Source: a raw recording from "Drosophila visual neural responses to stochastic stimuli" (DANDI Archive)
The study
The authors alter ion channel expression in single cell types of the fly motion-detection circuit and ask how the timing of excitatory and inhibitory inputs relates to the speed tuning of the direction-selective T4 (light edge) and T5 (dark edge) cells. Neurons are imaged by two-photon microscopy in the optic lobe of living flies viewing visual stimuli.

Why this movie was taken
It is one of many recordings of the inhibitory amacrine cell CT1, from manipulated and control flies. This female Drosophila melanogaster carries RNAi against the calcium channel cacophony in CT1. One panel shows GCaMP6f fluorescence (brighter when calcium rises) in CT1 terminals in the lobula; excitation 930 nm. The clip is an excerpt (raw frames 7603-8382 of 11577), 4 raw frames averaged per movie frame, about 0.31 s apart, 0 to 59.69 s, assuming the stated 13 Hz rate (the series header says 3 Hz, taken to be an error). Smoothing 1 px, fixed contrast, enlarged 2x; stored frames appear already motion-corrected, and bleaching is uncorrected. Scale and stimulus times are not recorded; stripes or uniform background flicker are probably stray stimulus light. Brightness cannot be compared between movies. The clip was not chosen for its content and may be uneventful.

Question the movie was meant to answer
How does calcium in CT1 lobula terminals behave over time during visual stimulation when cacophony is targeted by RNAi?

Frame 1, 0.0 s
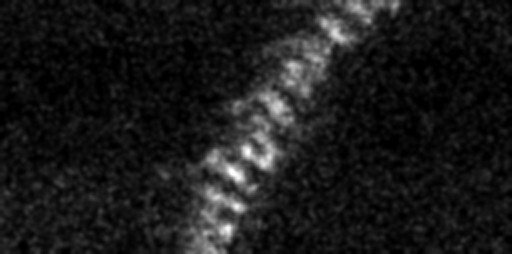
CT1 is a single, wide-field GABAergic amacrine cell per optic lobe. Known from other work, it sends one terminal into nearly every visual column, in medulla layer 10 and in lobula layer 1, and thin connecting neurites keep these terminals largely isolated electrically, so each acts almost like a private columnar neuron. In the lobula, OFF-pathway cells, chiefly Tm9, excite the terminals as their point of view darkens, and CT1 in turn inhibits T5 dendrites, helping them reject motion in the non-preferred direction. Cacophony is the pore-forming subunit of the fly's Cav2-type channel, which opens on depolarization. Knocking it down should weaken or reshape calcium entry, and with it probably the timing of GABA release, although RNAi may leave some channel behind and other calcium routes intact.

Here the lobula terminals form a band of repeated, elongated compartments lying across the layer, consistent with one per column. GCaMP6f is detectable all along the band, with several terminals toward one end brighter than others. One frame cannot separate higher calcium from more indicator or better focus, so whether these terminals are resting or responding is still open; the knockdown has at least left their columnar arrangement recognizable.

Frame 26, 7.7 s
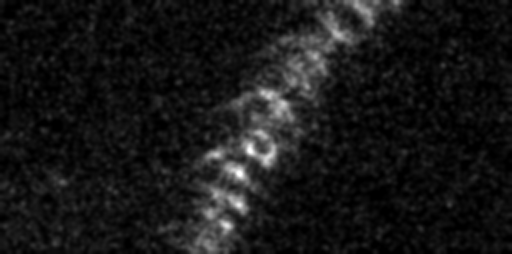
The CT1 terminals hold a steady calcium signal for about 3.5 s and then dim together. Between 3.7 and 4.3 s the whole band loses about a tenth of its brightness, recovers partly around 5.8 s and is low again from 7.1 to 7.7 s. Columns far apart fall within the same second and no wave passes between them, as expected if a common drive to all terminals weakened; a slow shift in depth could also contribute. The same compartments that were brightest at the start remain so, which suggests that their lead reflects lasting differences in indicator content, resting calcium or depth.

Single terminals also brighten briefly, as around 1.2 s, within the frame-to-frame scatter, and their outlines soften and sharpen as the brain probably shifts slightly through the focal plane. For example, one terminal closes into a ring, loses its upper side at 6.5 s and regains it by 7.7 s, too fast for remodelling. The ring probably encloses unlabelled processes, perhaps of columnar partners.

Without stimulus times or a control, the movie cannot tell what cacophony knockdown contributes to this small signal.

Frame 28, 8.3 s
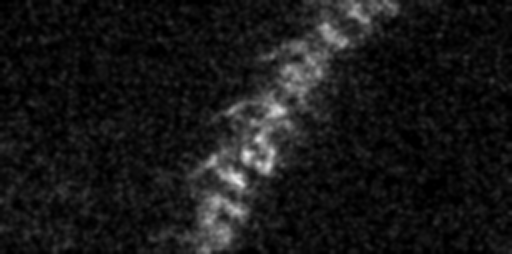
The CT1 terminals keep the same low calcium signal; over this 0.6 s the imaging plane probably cuts them at a slightly different depth. Several neighbouring terminals change outline together. The ring breaks up at 8.0 s and is an irregular, longer loop by 8.3 s, while the brightest spots in the terminals beside it spread and dim slightly. A calcium rise or fall would change a terminal's brightness more than its shape.

The new section does reveal more of the cell's anatomy: by 8.3 s thin processes extend from at least three terminals, all toward the same side of the layer, the clearest as an arch that was already faintly present at 7.7 s. These are probably fine CT1 neurites, perhaps the thin links thought to isolate terminals electrically, though their onward course is not visible. Their appearance therefore need not mean that calcium has spread along them.

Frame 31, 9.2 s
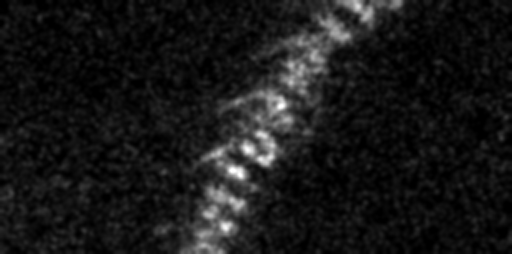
The CT1 terminals brighten only slightly over this 0.9 s, and what changes most is which parts of the cell are in sharp focus. The arched neurite has almost gone by 8.6 s, is barely traceable at 8.9 s and is distinct again at 9.2 s, along nearly its former course and joined to the same terminal. A second neurite, two terminals away, blurs and sharpens with it. Real retraction and regrowth would hardly restore the same paths this fast, so these are stable branches that the plane probably leaves and re-enters as the brain moves.

At 9.2 s several terminals also resolve into compact bright spots, and the former ring is a C-shaped rim beside a separate spot. The gaps between them darken as the spots brighten, which favours sharper focus. Averaged along the whole band, though, the signal is about 6% higher at 9.2 s than at 8.3 s, a little above the usual scatter, so a small calcium rise shared by all columns may be starting.

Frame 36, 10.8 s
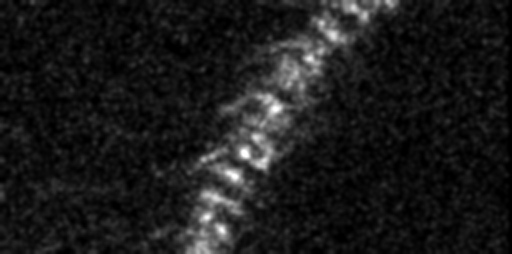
The CT1 terminals settle at a slightly higher shared calcium signal. The whole band dips at 9.5 s, then stays up from 9.8 to 10.8 s, close to a tenth above its level at 8.3 s. The blank background begins to flicker over the same period, without becoming brighter on average. If that flicker is stray stimulus light, a visual stimulus has come on and the terminals may be responding weakly in every column.

Most of the finer change is again probably brain movement through focus. Around 9.8 s the neurites blur or drop out across several columns, and by 10.8 s the one beside the ring is again a thin line on its old path, while the arch is only partly restored.

The shifting sections also clarify terminal structure. The bright spot that looked separate from the C-shaped rim at 9.2 s joins it in a nearly closed ring at 10.5 s, so the two are probably parts of one terminal. Two columns away, patchy spots become a continuous bar across the layer at 9.8 s. Bright spots may therefore be thicker parts of a terminal, not local calcium hotspots, so activity is better judged over whole terminals.

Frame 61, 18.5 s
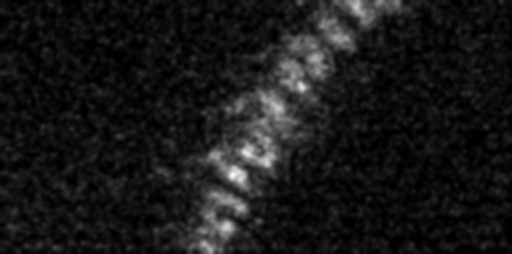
The CT1 terminals show a brief calcium rise shared by the whole visible band. Their signal climbs from 12.6 s, peaks at 13.5 s about a fifth above its previous level, and falls over the next second or two, back to baseline by about 15.4 s. Every stretch of the band takes part and nearly all peak in the same frame, so the signal does not travel from column to column; a drive common to all columns is more likely. The background flicker that began near 9 s also stops at about 14 s, consistent with a response during a visual stimulus, although its cause is not recorded. The brain shifts at the onset, so depth may add to the size of the rise, but the terminals keep their pattern while bright terminals and dim gaps brighten in the same proportion, which favours calcium. Some calcium entry therefore probably survives the cacophony knockdown.

The ring lasts from 12.0 to 16.0 s, then is broken at 17.2 s and by 18.5 s has become a dimmer outline with a smaller opening. The adjacent terminal stays bright, so another section through the ring is likelier than a loss of calcium. The arched neurite has faded as well, and the other is a short stub. Farther along, a blurred patch now divides into separate terminals, consistent with columnar units.

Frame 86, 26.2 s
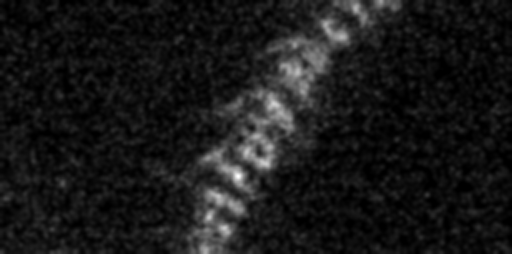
The CT1 terminals go through a small, shared rise and fall in calcium signal. The band steps up by almost a tenth at 19.1 s, stays near that level apart from a dip at 20.0 s until 23.7 s, and drops by a similar amount between 23.7 and 24.3 s. The background flickers over almost the same period, about 19 to 24 s, as it did around the rise at 13.5 s, while its average brightness does not increase. If the flicker is stray stimulus light, the terminals respond weakly while the stimulus is on. Nothing spreads between columns, and low signal persists to 26.2 s.

Focus changes the outlines meanwhile: the neurites blur at 24.9 s, when the image shifts sharply, and by 26.2 s the ring is crisp and closed again with a dimmer rim. The signal was already down by 24.3 s, when the neurites were still distinct, so defocus alone does not explain the fall.

A second terminal, several columns away, also outlines a dark centre: it is U-shaped at 22.2 s and a C-shaped rim at 26.2 s. A hollow form is therefore probably not peculiar to one column, which fits terminals wrapping around unlabelled partners. The neurite beside the ring reaches toward the adjacent terminal, but its parent is unclear.

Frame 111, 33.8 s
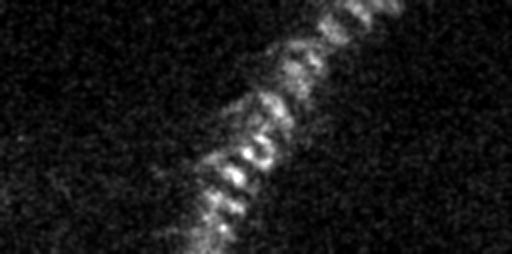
The CT1 terminals again rise together by about a tenth and hold that level. They are dim until 28.9 s, brighten between 29.2 and 30.5 s, and stay up to 33.8 s, with one dip at 33.2 s as the brain shifts. The background flickers from about 29 s onward, as it did during the shared rises around 13.5 s and from 19 to 24 s. This repeated pairing makes a visual response more likely than chance focus changes, if the flicker marks stimulus light. The rise is small and plateau-like, and neighbouring columns share it without a visible delay.

Within this plateau the ring changes shape, from closed to open and elongated to a C-shaped rim with a distinct side spot, and its side spot dims at 32.6 s while several other terminals do not. Shifting section probably explains these local differences.

At 32.6 s the neurite beside the ring is sharply drawn. The adjacent terminal then also shows a thin tail on its opposite side, gone by 33.8 s, so fine extensions are probably not confined to one side of the layer.

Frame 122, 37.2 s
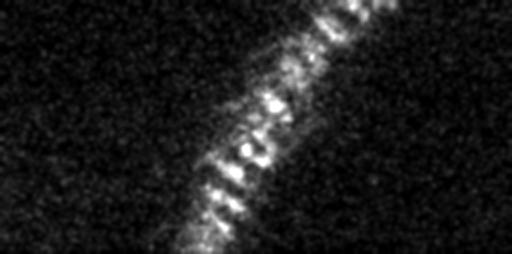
The CT1 terminals enter a large calcium rise shared along the whole visible band. They dim together to 35.1 s, then brighten over about 2 s, and at 37.2 s their signal is nearly 40% above that low point. The climb is steepest between 36.0 and 36.3 s, and distant columns rise together to within a frame or two, so common input is more likely than spread between columns. A wide-field darkening relayed by Tm9 is one possibility; a change in the fly's behavioural state is another, especially as the background flicker that accompanied earlier, smaller rises is absent. The surrounding neuropil does not brighten, which argues against stray light or a change in laser power.

Movement accompanies the onset: the ring changes shape and the blank margin at 36.0 s marks a large correction. It is unlikely to be the whole cause, because bright terminals and the dimmer gaps between them gain in the same proportion, and similar shifts at 7.7 and 24.9 s came with low signal. At 36.6 s the neurite beside the ring is sharp while the terminals are bright, so focus need not be traded for brightness. The rise therefore suggests that substantial calcium entry survives the cacophony knockdown, whether through residual channel or another route.

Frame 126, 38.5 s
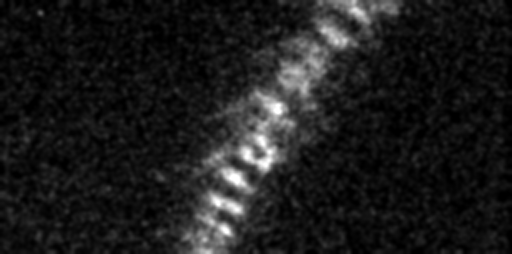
The CT1 terminals stay in their shared high-calcium state after the peak. The band loses about a tenth of its height by 37.8 s, then holds nearly 20% above its usual level to 38.5 s. The raised signal still covers the whole visible layer, so the rise at 37.2 s is not a passing change in focus. Because GCaMP6f is a fast indicator, the sustained signal suggests that calcium itself remains elevated, through continued input or slow clearance.

Single terminals vary around this level. The arch-bearing terminal dims at 37.5 s and partly recovers at 38.2 s, the terminal beyond the adjacent one dims until 37.8 s and brightens again, and the ring's side spot fades after 37.8 s. Separate columnar inputs could add such differences, but the arch reappears as its terminal dims, which points to a shifting section on top of the shared rise.

By 38.5 s the side spot merges with the ring's rim, and the two spots of the terminal beyond the adjacent one form a continuous bar across the layer. Both support reading such spots as thicker parts of single terminals.

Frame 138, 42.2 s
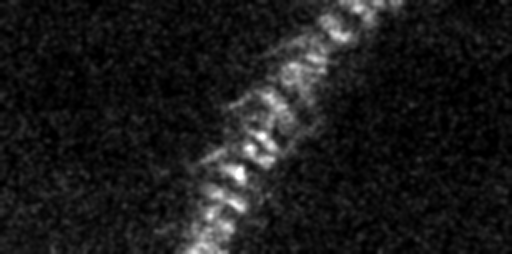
The CT1 terminals now let their shared calcium rise decay. The signal holds about 17% above its usual level to 40.3 s, drops below half its peak height at about 41 s and is only about 6% up at 42.2 s. All stretches of the band decline over these seconds, those at one end more slowly, as expected if a common drive ends and calcium is cleared. The background begins to flicker again at about 39 s, but the signal falls during it, so this decline does not follow the possible stimulus in the way earlier smaller rises did.

Local shape changes add to the decline. The ring comes apart into a side spot and two bars by 42.2 s while the neurites sharpen, so the plane is probably shifting toward thinner parts of the cell; the adjacent terminal keeps its bright core.

This section shows the fine branches well: the arch, the neurite beside the ring and a third by the blurred patch run nearly parallel out of the same side of the layer, suggesting a repeated columnar arrangement. A fainter process leaves near the ring on the opposite side, supporting extensions on both sides.

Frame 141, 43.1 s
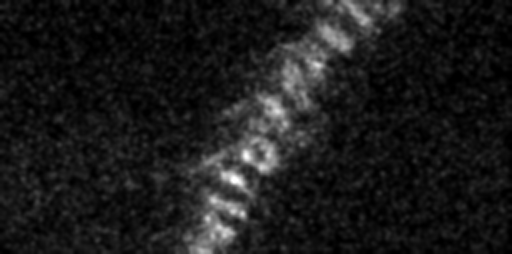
The CT1 terminals complete most of the calcium decline that followed the peak at 37.2 s. Averaged along the band, the signal slips from about 6% to about 2% above its usual level, a small continuation of the earlier fall. The ring and the arch-bearing terminal brighten slightly at 42.5 s and the ring's rim is softer again by 43.1 s, but these local fluctuations do not reverse the shared trend.

The ring's separate pieces join into an open U by 42.5 s and a nearly closed ring at 43.1 s, again fitting one terminal around an unlabelled centre, cut at changing depths. The neurite beside it blurs and returns on its old path, while the process on the ring's opposite side is lost. At 43.1 s both neurite and closed ring are visible, so the plane is probably shifting or tilting unevenly across the cell.

The adjacent terminal again shows a thin tail on the opposite side, as at 32.6 s, supporting a stable extension there.

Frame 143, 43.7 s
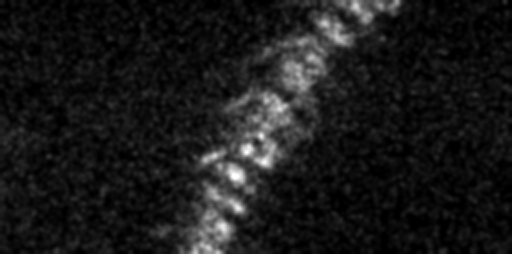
The CT1 terminals stay close to their usual calcium level after the long decline; over this 0.6 s the plane probably moves out of and back into sharp alignment with the cell's fine branches. At 43.4 s the terminals soften together, the ring opens into a U and the neurite beside it shrinks to a patch touching the adjacent terminal. By 43.7 s that neurite is a short, bright bar, the arch is crisp, and the third branch, by the blurred patch, is distinct again.

The bar is brighter than at 43.1 s, so calcium rising within that neurite is conceivable. But all three branches sharpen together while the terminals show no matching general rise, which favours focus.

The ring now appears as a side spot, a small spot opposite its base and an angular rim, probably still one terminal. The adjacent terminal keeps its bright core but is rounder, and only a faint separate patch remains near its tail. A gap now partly separates it from the neurite, so their connection is uncertain.

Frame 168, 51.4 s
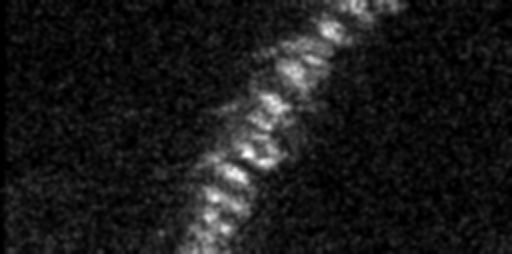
The CT1 terminals finish their slow return to baseline and then start to rise together again. The band sinks a few per cent further to a low at 48.0 s, brightens from about 49.5 s and by 51.4 s stands over a tenth above that low. The background flicker resumes at about 49 s, so this is another small shared rise paired with possible stimulus light. One spot in the arch-bearing terminal brightens at 46.2 s but has faded by 47.4 s without involving its neighbours, so it could be noise, focus or a brief local calcium rise.

At 51.4 s both main neurites blur and a blank margin marks a large motion correction, so a new section adds to the change in individual terminals. That section resolves a second bright compartment in the formerly dim zone between the arch-bearing terminal and the ring, either another columnar unit or part of the same terminal. The ring, fairly stable from 47.4 to 50.2 s, becomes wider and irregular.

At 50.2 s the neurite beside the ring is a long, straight line heading toward the ring and clear of the adjacent terminal, so it probably does not belong to that terminal.

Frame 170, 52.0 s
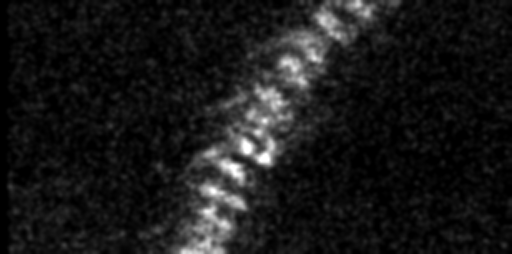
The CT1 terminals brighten together in a second strong shared rise. Within one frame, between 51.4 and 51.7 s, the band gains more than a tenth, and it is still about 14% above its usual level at 52.0 s. The background flicker continues, so a visual stimulus may be on. The brain moves at the same time, with both main neurites blurred at 51.7 s and partly redrawn by 52.0 s, so some of the abrupt step may be a change of section; its extent along the whole layer favours calcium as the main part.

Neighbouring columns add their own changes. The ring's side spot and base grow brighter and more compact by 52.0 s, while the arch-bearing terminal breaks into dimmer patches, losing its compact brightness. Separate columnar inputs could produce such a mismatch, but uneven movement through focus is likelier.

The second compartment between the arch-bearing terminal and the ring looks partly continuous with that terminal at 51.7 s, which mildly favours one hollow terminal over two columnar units. The terminal beyond the arch-bearing one becomes a hooked rim around a dark pocket at 52.0 s, again fitting CT1 wrapping around unlabelled partners.

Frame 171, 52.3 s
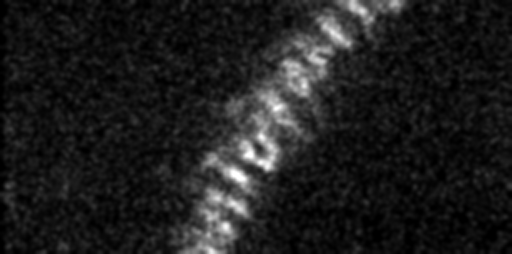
The CT1 terminals remain in the shared calcium rise, with the band about 19% above its usual level at 52.3 s. The signal stays high although the outlines change again within 0.3 s, so the rise does not depend on one particular section. The ring's compact side spot and base spread into a nearly closed rim around a dark centre, while the adjacent terminal keeps its bright core. Signal redistributed around the rim fits another section through a hollow terminal better than calcium decaying in it. Both main neurites shrink to diffuse patches at the same time, as expected if the plane moved.

The terminal beyond the arch-bearing one, hooked at 52.0 s, now almost encloses its dark pocket, strengthening the view that several terminals wrap unlabelled partners. From the arch-bearing terminal's region, a thin process now slants out on the side opposite the arch, further evidence that fine extensions leave both sides of the layer. The patch left by the neurite beside the ring lies near the adjacent terminal, so its parent terminal is still uncertain.

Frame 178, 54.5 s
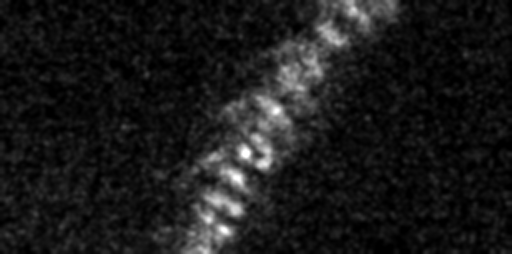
The CT1 terminals let their shared calcium rise decay over these 2.2 s. The band falls from about 19% to 6% above its usual level, unevenly from frame to frame but in the same direction along the whole layer. The background flicker stops at about 54 s. The gradual fall, like the slower one after 37.2 s, is what calcium clearance after a common drive would produce, and it makes a simple jump in focus a poorer explanation.

The arch-bearing terminal keeps a bright core, while the two terminals beyond it lose their separate outlines by 53.8 s and stay a dim, mottled patch at 54.5 s. Falling calcium would hardly erase the boundary between them, so part of the layer has probably also tilted out of focus. Both main neurites sharpen together at 52.6 and 53.5 s and blur between, again on their old paths, supporting movement.

The ring goes from broken to a hooked rim at 53.5 s, nearly closes at 53.8 to 54.2 s, then splits into a compact side spot and a hook. The spot stands out at 54.5 s while the band as a whole dims, so a new section is likelier than a local calcium rise. The dark pocket beyond the arch-bearing terminal is no longer distinct, so wrapping there is less secure than at the ring.

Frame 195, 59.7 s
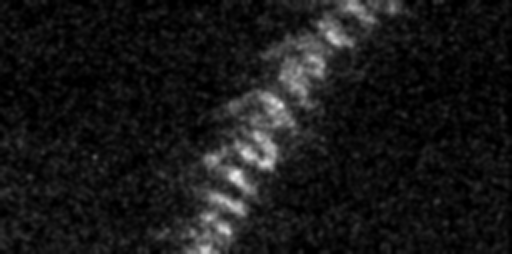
The CT1 terminals finish the shared calcium decline and rest at a low, steady level. The band returns to its usual brightness by 54.8 s and stays within a few per cent of a slightly lower level from 56.6 s to the end, with no new shared rise. The ring's side spot dims by 55.4 s, brightens at 56.3 s, merges into a nearly closed rim at 57.2 s, is distinct again at 57.8 s and is a dimmer, longer bar by 59.7 s. This alternation with shape fits a shifting section better than local calcium entry and decay.

At 59.7 s the arch is partly redrawn on its old path, and the terminal beyond the adjacent one forms a continuous bar. Beyond the arch-bearing terminal, a small loop encloses a dark centre, so wrapping there regains some support.

Over this minute CT1 keeps its columnar terminals and shows several calcium rises shared by all visible columns, the strongest peaking at 13.5, 37.2 and about 52 s. The knockdown has therefore not abolished calcium signals here; whether it makes them smaller, slower or different in timing needs stimulus times and matched control flies.

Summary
CT1 is a single GABAergic amacrine cell whose terminals repeat column by column. From other work, its lobula terminals are packed with those of Tm1, Tm2 and Tm9 and synapse on T5 dendrites (PMC6338461); they are excited by darkening, Tm9 being their main input (PMC8371135), and their inhibition probably sharpens T5's direction selectivity. Cacophony, a Cav2-type channel, probably carries much of the calcium that enters them.

Here the terminals keep their columnar arrangement and fluctuate together. Three calcium rises cover the whole visible band: one peaks at 13.5 s, about 20% above baseline, and is over by about 15.4 s; the largest climbs from 35.1 s to 37.2 s, nearly 40% from its low point, and decays to baseline by about 43.5 s; the third steps up at 51.7 s, about 20%, and is gone by 54.8 s. Smaller plateaus of about a tenth occupy roughly 19 to 24 s and 29 to 34 s. Columns rise together and nothing visibly spreads between them. On top of this, one terminal repeatedly appears as a ring, hook or separate spots, and fine neurites vanish and return on the same paths; brain movement through the focal plane explains these best.

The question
The movie answers how the terminals behave: with cacophony targeted, they still show shared calcium rises of roughly 10 to 40%, lasting two to eight seconds, over a stable baseline. Bright terminals and dim gaps brighten in the same proportion, their pattern is retained, the surrounding neuropil stays level and comparable shifts at 7.7 and 24.9 s bring no rise. Calcium is therefore the likelier cause, although movement at the onsets may add to their size.

Stimulus times are not stored, but the background flickers for about 4 to 5 s every 10 s (about 9 to 14, 19 to 24, 29 to 34, 39 to 44 and 49 to 54 s), probably stray stimulus light. The terminals are brighter than just before in four of these five periods and usually fall near their end, suggesting a visual response. The largest rise starts between flicker periods, so something else, perhaps an unseen stimulus or the fly's state, can also drive CT1.

The movie does not show what the knockdown changes. Some channel may remain, or other routes may supply the calcium. Other clips do not settle it: another knockdown fly also shows slow fluctuations of tens of per cent, two control clips vary less and a third varies more but moves strongly, and sections and contrast differ. Matched controls, stimulus times and a measure of knockdown strength are needed.

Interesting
1. Neighbouring columns brightened almost simultaneously at 13.5, 37.2 and 51.7 s, although CT1 terminals are thought to be largely isolated from one another. A wide-field stimulus reaching each column separately, or modulation linked to behaviour, could synchronize them. I am fairly confident that the rises are shared, less so of the cause. Stimulus and behaviour records, with a calcium-insensitive second fluorophore, would test this.

2. One terminal encloses an unlabelled centre, seen as a ring at 10.8 and 38.5 s and a hook at 59.7 s; a smaller loop lies several columns away at 59.7 s. CT1 may wrap columnar partners such as Tm9 axons or T5 dendrites. I am fairly confident of the hollow form in the first terminal, but not of the partners. Two-colour labelling or electron-microscopy reconstruction could test this.

3. Fine neurites leave the terminals mainly on one side of the layer (10.8 and 42.2 s), with fainter processes opposite. They may be the thin links thought to isolate terminals electrically. I am confident that they are stable, less so of their parent terminals or function. Tracing them in image stacks with a calcium-insensitive label would help.

